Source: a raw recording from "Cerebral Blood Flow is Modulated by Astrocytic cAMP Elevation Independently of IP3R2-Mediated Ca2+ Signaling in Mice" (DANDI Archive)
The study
The authors ask whether raising cAMP in mouse cortical astrocytes changes vessel diameter, and whether this needs calcium release through the IP3 receptor type 2. Astrocytes express bPAC, a bacterial enzyme that makes cAMP under blue light; IP3R2 knockouts, startle and whisker stimulation serve as comparisons.

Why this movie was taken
It is one of many raw recordings, here a control for the bPAC mice, not chosen for what it shows. Female C57BL/6j mouse, 11 weeks, ketamine-xylazine anaesthesia; somatosensory cortex seen from above by one-photon macroscope. A red astrocytic calcium indicator (560 nm excitation) brightens as calcium rises; vessels are dark, single cells are not resolved. Left: fluorescence, fixed contrast. Right: smoothed change from the first 14 s (mid-grey none, white +20%, black -20%). The clip runs 0 to 89.4 s, 150 frames about 0.6 s apart, each averaging three raw frames (raw 255-704 of 1600, 5 Hz). A 25 ms blue pulse is expected at about 14 s, but its time is not stored in this file. Bleaching and motion are uncorrected; blood volume, movement and bleaching also alter brightness. Scale and any control virus are not stated; the picture may be rotated or mirrored.

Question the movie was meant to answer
Without bPAC, does the astrocyte calcium signal change around the time of a brief blue-light pulse and, if so, when, where and in which direction?

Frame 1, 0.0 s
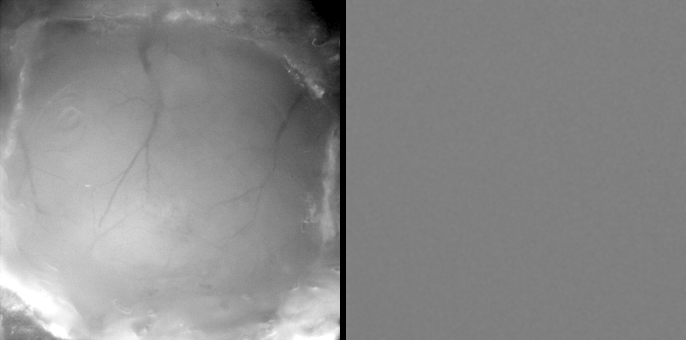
Astrocytes tile this patch of somatosensory cortex, wrapping synapses with fine processes and vessels with endfeet, and the pooled calcium of many of them is what the indicator reports here. Branching surface vessels cross the cortex as dark trees because haemoglobin absorbs the 560 nm excitation; their type, arterial or venous, cannot be settled from this view. The uneven brightness of the tissue probably reflects indicator expression, illumination and window optics as much as resting calcium.

In other work, noradrenaline and other transmitters acting on Gq-coupled receptors make astrocytes release stored calcium through IP3R2, often across wide areas during startle, while ketamine-xylazine strongly suppresses such activity. Gs-coupled receptors instead raise cAMP, the step bPAC replaces with light. These astrocytes should lack bPAC, so the coming blue pulse tests what light alone does, whether by heating, by acting on the indicator itself or through the animal seeing the flash.

For now the astrocyte network looks quiet: the change map is almost evenly mid-grey, with no patch, wave or vessel-shaped pattern standing out. This frame belongs to its own 14 s baseline, so it shows only that calcium and blood volume start close to their early average.

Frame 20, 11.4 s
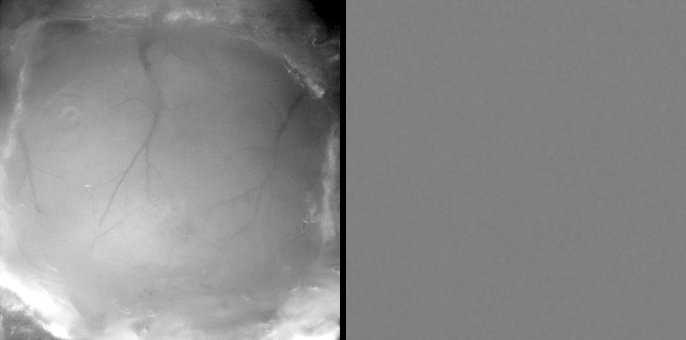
The astrocyte network stayed at rest through these 11 s: pooled calcium held within about 0.3% of its average, with no patch, travelling wave or vessel-following band rising above the faint grain of the change map. The surface vessels kept their courses with no obvious widening or narrowing, and no vessel-shaped pattern points to a shift in blood volume or position.

This steadiness fits ketamine-xylazine holding back the noradrenergic and other Gq drive that would open IP3R2 stores, though the movie cannot identify the cause. Small or unsynchronised calcium events in single astrocytes could also continue unseen, because the signal averages over many cells. The central cortex already slips relative to the window margin, by about 0.8% per minute, too little to see in one frame. Bleaching of the indicator probably explains it, and since it runs before any pulse, light cannot have started it. A sizeable, widespread change near the expected pulse would still stand out clearly.

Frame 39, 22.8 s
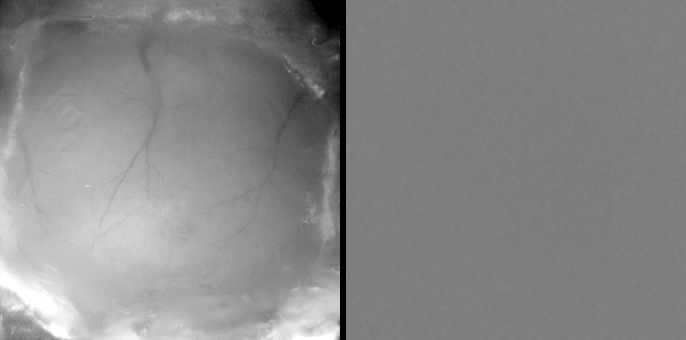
The astrocyte network stayed quiet through the expected pulse time: from just before 14 s to almost 9 s after it, the pooled calcium signal shows no step, patch, wave or vessel-following band. The field dims slowly, by about 0.3% on average and 0.4% in the central cortex, with tissue toward one edge lagging by about 0.2%. The centre keeps slipping from the margin at the rate it had before 14 s, which fits continuing bleaching better than a response, though a calcium or blood-volume change of a few tenths of a percent cannot be excluded.

The contrast with the cAMP enzyme is large. In one bPAC mouse recorded the same way, central calcium starts rising about 2 s after the expected pulse and stands 9% up by this time. Startle-driven noradrenaline also raises astrocyte calcium widely in awake mice, so any flash did not strongly engage that route either, as might be expected under ketamine-xylazine.

Blue light can itself increase blood flow under ketamine-xylazine, and cortical LED light dilated arterioles in awake controls, probably because they saw it (PMC10487464). Here the main surface vessel keeps its width to within about two percent across the expected pulse.

No flash is visible, so the frames cannot confirm that the pulse arrived. If it did, light without bPAC caused no sizeable early calcium response; a slower one remains possible.

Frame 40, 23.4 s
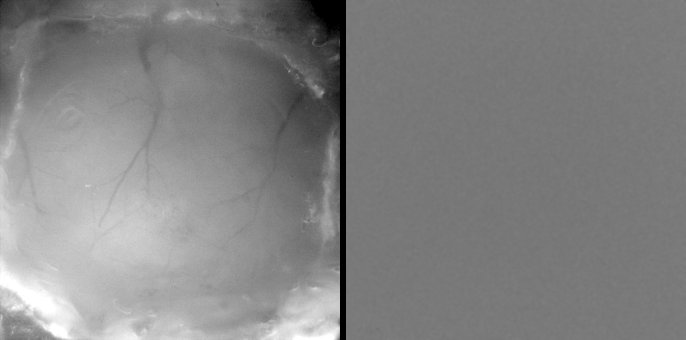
The astrocyte network still shows no localised calcium response, but its pooled signal drops by roughly one percent almost everywhere within 0.6 s. The dimming has no focus, travelling edge or vessel-shaped pattern, and the surface vessels keep their course and apparent width.

A calcium fall is a weak explanation: it would require astrocytes across the whole window to clear calcium together, and the window margin, where the brightness need not come from astrocytes, darkens about as much. A rise in blood volume absorbing more of the 560 nm light would probably be slower and follow the vessels or vary across the tissue. A small fluctuation in excitation light is more likely. Bleaching, favoured earlier for the slight dimming, is too gradual to explain this step.

One frame cannot show whether the drop lasts, and it neither marks the blue pulse nor establishes a delayed response to it.

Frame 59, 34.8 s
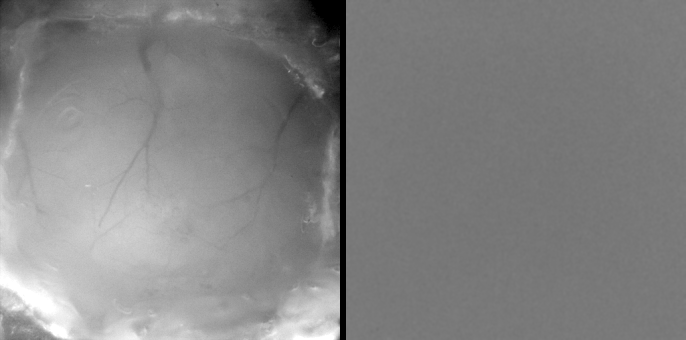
The astrocyte network shows no delayed calcium response over these 11 s, which carry the recording to about 21 s after the expected pulse. No patch or wave rises in the pooled signal, and the surface vessels keep their course and apparent width.

The roughly one percent dimming persists with little further change, so it was not a single-frame dip. A lasting small drop in excitation, with some bleaching, probably explains it best. The central cortex now sits about 1.5% low and the window margins about 1% low on every side, a gap that has widened at the same slow rate since before the expected pulse. Averaged over several seconds, the large surface vessel dims about 0.1% less than the tissue beside it. Dilation would do the reverse, so this argues against a rise in blood volume in that vessel, although it says little about capillaries. A slight, widespread fall in calcium remains possible, though nothing specifically supports it.

If the pulse arrived, astrocytes presumed to lack bPAC showed neither a sizeable early response nor a slower one within this time. Anaesthesia could also hide any arousal effect of the light, so this result need not hold in an awake mouse.

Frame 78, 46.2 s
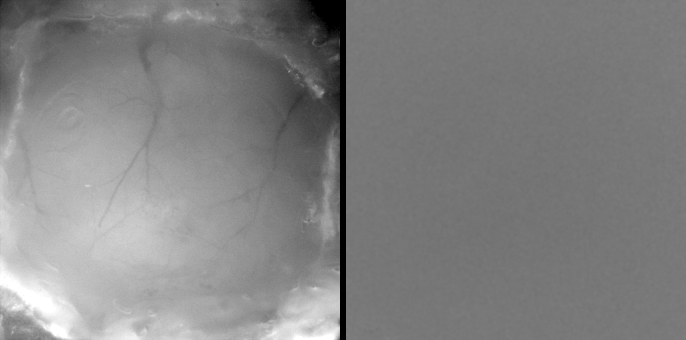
The astrocyte network remains without a detectable calcium response out to about 32 s after the expected pulse. The pooled signal forms no patch or wave, and the surface vessels keep their course and apparent width.

The signal stays one to two percent below its early level, with any further dimming close to the flicker between frames. The shallow dip noted earlier deepens slightly, leaving the central cortex about 0.6% dimmer than the window margins all round. That makes a pure drop in excitation less sufficient, since it should lower all fluorescence by nearly the same fraction. Indicator bleaching, stronger where light and labelled tissue are greatest, probably adds to it. The dip's steady growth, at about 0.8% per minute both before and after the expected pulse, gives no sign that light changed its course. A small, diffuse calcium fall or capillary blood-volume rise would look similar, and one wavelength cannot separate them.

Slow calcium release following a flash thus gains no support here, although weak or unsynchronised activity in individual astrocytes would still average out.

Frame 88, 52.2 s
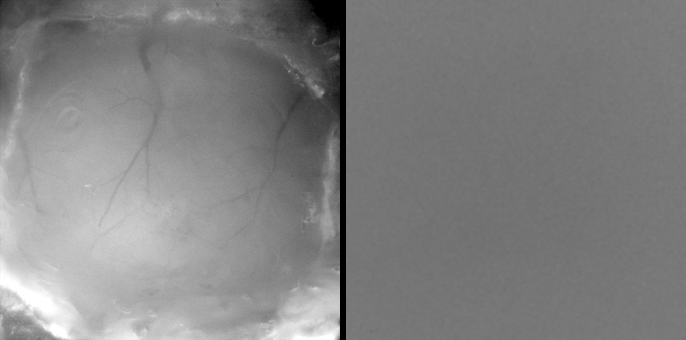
The astrocyte network did not visibly change over these 6 s, now about 38 s after the expected pulse. Its pooled calcium stays one to two percent below the early level with no patch or wave. The differences between neighbouring frames are no larger than the usual flicker, and the surface vessels keep their course and apparent width.

The shallow central dip also persists, with the central cortex about 0.7% dimmer than the window margins all round. Its slow, steady growth suits the mix of lower excitation and bleaching proposed earlier, though it does not rule out a small, diffuse shift in calcium or blood volume.

In other work, spreading depolarisation sends a large astrocyte calcium wave across cortex at millimetres per minute. Nothing like that front appears, so neither the surgery nor any light delivered has visibly triggered one in this window.

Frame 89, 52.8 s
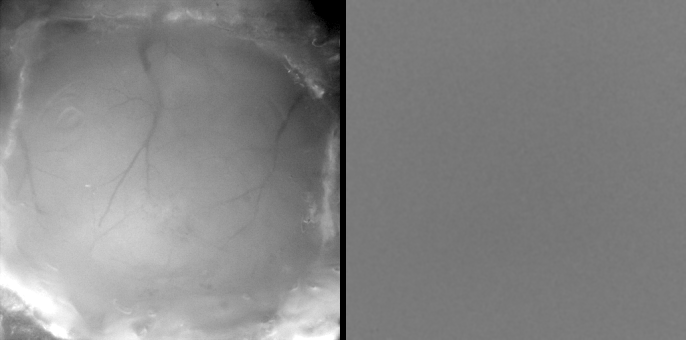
The astrocyte network shows no calcium event here. Its pooled signal rises by roughly half a percent almost everywhere within 0.6 s, and it stays below its early level. The rise has no focus, front or vessel-following band, the shallow gradient across the cortex remains, and the surface vessels keep their course and apparent width.

A real calcium rise would require astrocytes across the window to release calcium nearly together, whereas in other work such broad responses usually build over a second or more. A fall in blood volume would probably be slower and follow the vessels. A small fluctuation in excitation light is the likelier cause, and bleaching cannot produce a brightening. If the rise lasts, the earlier idea of a lasting drop in excitation becomes a level that drifts both ways, but one frame cannot show that. Coming about 39 s after the expected pulse, it is not evidence of a light response.

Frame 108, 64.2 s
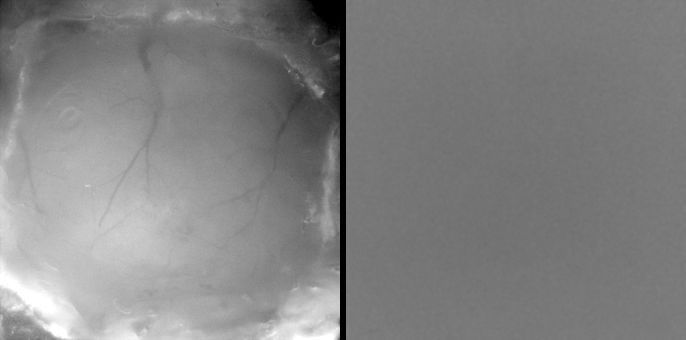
The astrocyte network stays without a detectable calcium event to about 50 s after the expected pulse. Its pooled signal forms no patch or front. The rise at 52.8 s continued for one more frame, partly reversed at 54.0 s, then faded slowly, leaving the whole field about 1.3% and the central cortex about 1.9% below the early level. The window margin rose and reversed with the tissue, which supports a fluctuating excitation level over calcium release.

The central cortex is now about 0.9% dimmer than the margins, as expected if gradual indicator bleaching adds to those fluctuations. A slow, diffuse calcium fall or capillary blood-volume rise could also favour the centre, so the dip does not settle the cause.

In other work, surface arteries can oscillate in diameter near 0.1 Hz, even without a stimulus. The main vessel here shows no such rhythm above about half a percent of its apparent width. It appears only faintly in the averaged change map, dimming less than the tissue beside it, the opposite of dilation. Vasomotion in this vessel therefore does not explain the drift.

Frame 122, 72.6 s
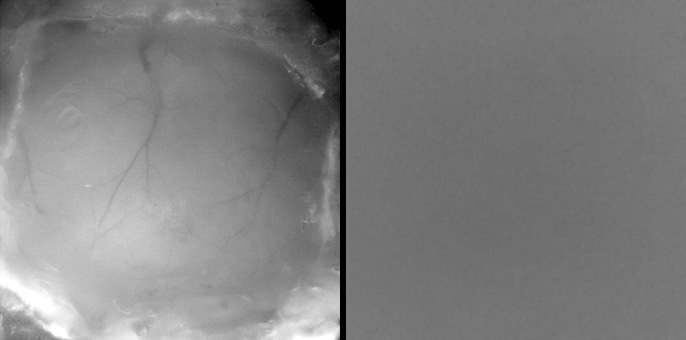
The astrocyte network shows no calcium event over these 8 s, which reach about 59 s after the expected pulse, but its pooled signal drops again. Between about 66 and 68 s the whole field dims by 0.5 to 0.7% and stays there, ending near 1.9% below the early level and 2.6% in the central cortex. The window margin drops nearly as much, without a focus, front or vessel-shaped band, so this resembles the fall at 23.4 s spread over about two seconds. Another small change in excitation is likelier than astrocytes clearing calcium together.

Underneath it, the centre keeps dimming slowly relative to the margins, which still fits gradual bleaching, although a small, diffuse calcium fall or blood-volume rise remains possible. Resting astrocytes have little calcium to lose, so a modest decrease would be harder to detect than a release.

In other work, blue light makes the red indicator R-GECO1 brighten without calcium, fading with a half-life under a second, whereas RCaMP does not (PMC3586699). No such brightening appeared around the expected pulse. After a confirmed 1 s blue pulse in this same mouse, the signal returns to its trend within about a frame of the light ending, so a lasting indicator artefact is unlikely.

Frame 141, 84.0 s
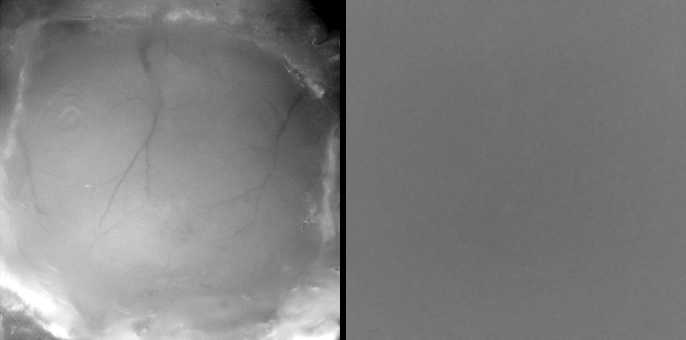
The astrocyte network did not visibly change over these 11 s, which reach about 70 s after the expected pulse. Its pooled calcium signal forms no patch or front, and the surface vessels keep their course and apparent width. The field sits about 2.1% below its early level and the central cortex 2.9%, with any further fall close to the flicker. That still fits bleaching plus fluctuating excitation, though a small, diffuse calcium fall or blood-volume rise cannot be separated from it.

In other work, a 50 ms flash on neurons with bPAC opens a cAMP-gated channel whose current then halves in about 10 s (PMC8522238), so cAMP outlasts a brief pulse by tens of seconds at most in that setting. In the bPAC mouse recorded like this one, calcium rises and returns to its early level by about 32 s, then settles two to three percent low. This recording spans all of that in astrocytes presumed to lack the enzyme. If the pulse arrived, light alone produced no sizeable calcium change in this anaesthetised mouse. The late low level of the bPAC mouse is no deeper than the dimming here, so it need not be a calcium fall.

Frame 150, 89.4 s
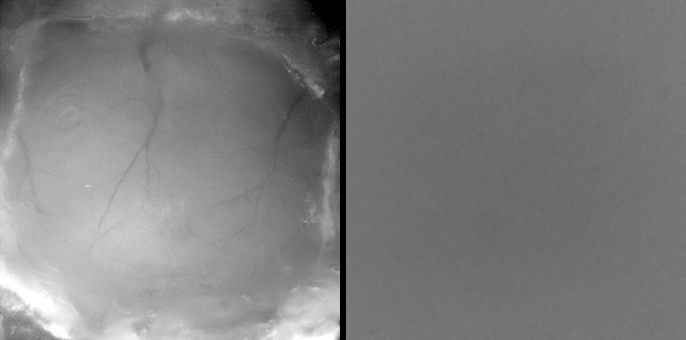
The astrocyte network ends the recording as it began, with no detectable calcium event. Over these last 5 s, to about 75 s after the expected pulse, its pooled signal stays about 2.3% below the early level, and about 3% in the central cortex, differing between frames only by flicker. No patch or front forms. The large surface vessel keeps its apparent width and has dimmed about 0.2% less than the tissue beside it, as expected if labelled tissue bleaches and not if the vessel had dilated.

Across the whole movie, then, astrocytes presumed to lack bPAC show no localised or wave-like calcium response, only a slow, central decline with small field-wide jumps. The decline of the centre relative to the margins began before the expected pulse and kept nearly the same rate after it, and none of the jumps falls near that time. Bleaching plus fluctuating excitation probably explains most of it, but a small calcium fall or capillary blood-volume rise could be hidden within it.

With no confirmed flash and one anaesthetised mouse, this is compatible with blue light alone having little effect but cannot establish it; single-cell activity would also go unseen.

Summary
Cortical astrocytes release stored calcium through IP3R2 when noradrenaline or other transmitters activate their Gq-coupled receptors. Gs-coupled receptors instead raise cAMP, the step bPAC replaces with light. Here the pooled signal of many astrocytes, presumed to lack bPAC, was followed for 89.4 s under ketamine-xylazine.

The astrocyte network stayed within about 0.3% of its early level until 14 s, and no step appeared around the expected pulse. The whole field, window margin included, fell by 0.8% at 23.4 s, rose by 0.5% at 52.8 s and fell again by 0.5 to 0.7% between about 66 and 68 s. Beneath these jumps the central cortex dimmed relative to the margins at about 0.8% per minute from the start, ending 3% low against 2.3% for the whole field. No patch or wave formed. The main surface vessel kept its width and dimmed slightly less than its surroundings. Bleaching plus fluctuating excitation probably explains most of this, but a small, diffuse calcium fall or capillary blood-volume rise could be hidden in it. The anaesthetic may have kept the network quiet, which the movie cannot show.

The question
The movie answers this partly. No sizeable calcium change, up or down, appears around the expected pulse: by 22.8 s the field has dimmed by only 0.3%, and the centre's drift relative to the margins keeps nearly the rate it had before. In one bPAC mouse recorded the same way, central calcium begins rising about 2 s after the expected pulse and peaks 9% up at about 23 s, so a response of that kind would have been obvious. The step at 23.4 s goes the other way, affects the window margin almost as much as cortex and has no focus, so it is a poor candidate for a calcium response. Later frames show no localised response. The flash itself was not seen and its time is not stored, so the movie cannot prove that light was delivered and had no effect. One anaesthetised mouse cannot settle it. Activity in single astrocytes, or a field-wide change of a few tenths of a percent, could be missed.

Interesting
First, cortex dims more centrally than at its edges, from before the expected pulse. The other control recordings opened dim centrally too, and the bPAC mouse ends about 3% low after its rise. Bleaching is likely, so a late low signal in bPAC mice need not be a calcium fall. Confidence is high in the central dimming, moderate in its cause. Recordings without any pulse, a calcium-insensitive red fluorophore and a haemoglobin reflectance channel would test it.

Second, astrocytes produced no widespread spontaneous calcium event in 89 s. This could reflect anaesthetic suppression of noradrenergic drive, or simply a short recording. Confidence is high for large events, low for the cause. Imaging the same mouse awake, with startle as a positive control, and two-photon imaging of single cells would test it.

Third, the main surface vessel did not measurably dilate at the expected pulse. Blue light can increase blood flow under ketamine-xylazine, and cortical LED light dilated arterioles in awake controls (PMC10487464), so this matters for a control in a study of vessel diameter. The vessel may be a vein, and blur limits the measurement. Line scans of identified arterioles, with the flash recorded, would test it.

